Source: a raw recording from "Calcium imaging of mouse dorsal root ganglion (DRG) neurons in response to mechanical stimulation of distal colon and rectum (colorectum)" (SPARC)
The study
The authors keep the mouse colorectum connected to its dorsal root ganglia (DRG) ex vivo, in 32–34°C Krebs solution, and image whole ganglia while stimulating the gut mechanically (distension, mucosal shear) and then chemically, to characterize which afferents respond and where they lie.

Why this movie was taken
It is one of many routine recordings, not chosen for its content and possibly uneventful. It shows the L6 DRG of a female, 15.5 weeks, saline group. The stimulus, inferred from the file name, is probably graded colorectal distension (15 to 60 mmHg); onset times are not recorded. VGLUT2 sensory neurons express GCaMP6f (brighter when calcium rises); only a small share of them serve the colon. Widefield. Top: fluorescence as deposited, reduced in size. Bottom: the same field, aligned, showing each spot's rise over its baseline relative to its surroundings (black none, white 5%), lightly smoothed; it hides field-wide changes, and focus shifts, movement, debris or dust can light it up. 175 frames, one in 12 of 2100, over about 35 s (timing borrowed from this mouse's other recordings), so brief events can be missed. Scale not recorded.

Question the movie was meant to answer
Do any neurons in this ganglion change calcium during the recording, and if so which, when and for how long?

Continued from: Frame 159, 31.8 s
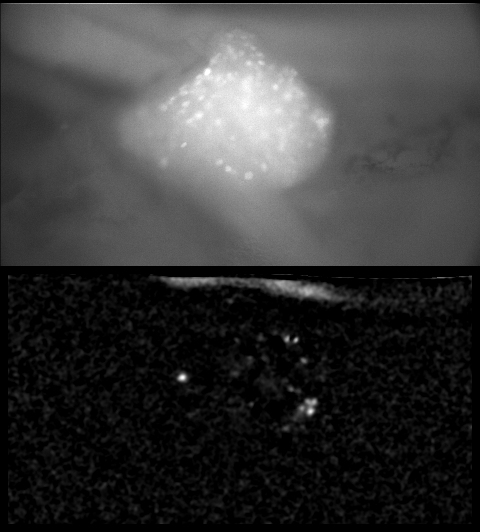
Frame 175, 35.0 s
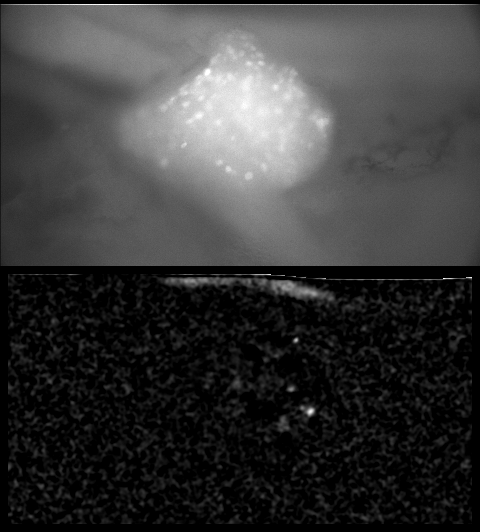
The outer left-flank neuron loses its raised signal in place, dimming from about 6% near 32.0 s to a trace by 34.0 s and vanishing by 35.0 s. The ganglion sits almost still meanwhile, so calcium clearing as spiking tapered off is the best reading. This is not the left-flank cell that answered the first stretch, which stays dark.

In the group low on the right side, the two upper somata are nearly back to rest by 32.4 s, about a second after the release, while the lower one stays bright and compact at about 7% to the end. It has kept this level for roughly 13 s, through two releases and one new stretch, so position is not the cause. Prolonged firing after the third stretch could hold calcium up; slow drift in depth at that soma is the main alternative.

The outer upper right flank spot dips at 32.8 s and recovers by 34.0 s, and a weak central patch comes and goes; neither is clear enough to call.

No fifth jump occurs. The recording ends with the gut probably at rest, two afferents low on the right quiet again and one beside them still raised.

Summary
L6 ganglion neurons carry signals from the periphery, including the colorectum, to the spinal cord. In stretch-sensitive afferents, mechanically gated channels depolarize the endings. When the resulting spikes invade the soma, calcium enters and GCaMP6f brightens.

Most visible somata stayed steady. The ganglion was still until 6.6 s, then was pulled toward its narrow end four times, at 6.6, 13.1, 19.7 and 26.1 s, sliding partly back at 11.7, 18.1, 24.7 and 31.2 s. Four holds of about 5 s match the published distension steps of 15, 30, 45 and 60 mmHg [PMC6513768]; the other two distension recordings of this ganglion that were checked show the same cycle and a shear recording does not. A left-flank neuron rose about 8% with the first pull and adapted by about 10.5 to 12 s. An upper central neuron and a site to its lower right rose with the first pull, stayed raised through the second and fell after its release. Low on the right side, two upper somata rose during the third and fourth holds and faded after each release, while a lower soma rose at 20 s and stayed up to the end. A neuron near the narrow upper end fired most in the third and fourth holds.

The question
Yes, probably: a few neurons change calcium, in step with likely distensions. The best are the two upper somata low on the right (about 20–25 and 26.5–32 s, 5–8%), with only a brief, weaker rise in the second hold at similar displacement. Next is the neuron near the upper end (peaks at about 21.1 and 26.6 s, weaker from 14 to 18 s). Both sites respond at two other focal planes and not to shear. The left-flank neuron (6.8 to about 12 s) and the lower soma low on the right (from 20 s) change as clearly but do not repeat in the other recordings. A late left-flank signal (29–34 s) is a different, outer cell that also flickers without distension. Pressure was not recorded, and sampling may have missed brief transients.

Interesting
The two upper somata respond little to the first two steps and more to the fourth than the third, as high-threshold muscular afferents might. I am fairly confident they follow distension, less so of the class, because depth may change with each pull. A pressure trace and a calcium-insensitive reference label would settle both.

The lower soma beside them starts with the third step and does not recover by 35 s. Prolonged after-discharge following noxious stretch is one guess; depth drift is another. A longer recording would show whether it decays, and intracellular recording whether it still spikes.

The ganglion's own motion marks the stimulus. The colorectum probably pulls on the pelvic nerve as it fills, and the incomplete return suggests residual tension. The repeated timing makes a gut origin likely, though not proven; comparing motion with pressure would test it, and distension after cutting the nerve should abolish it.

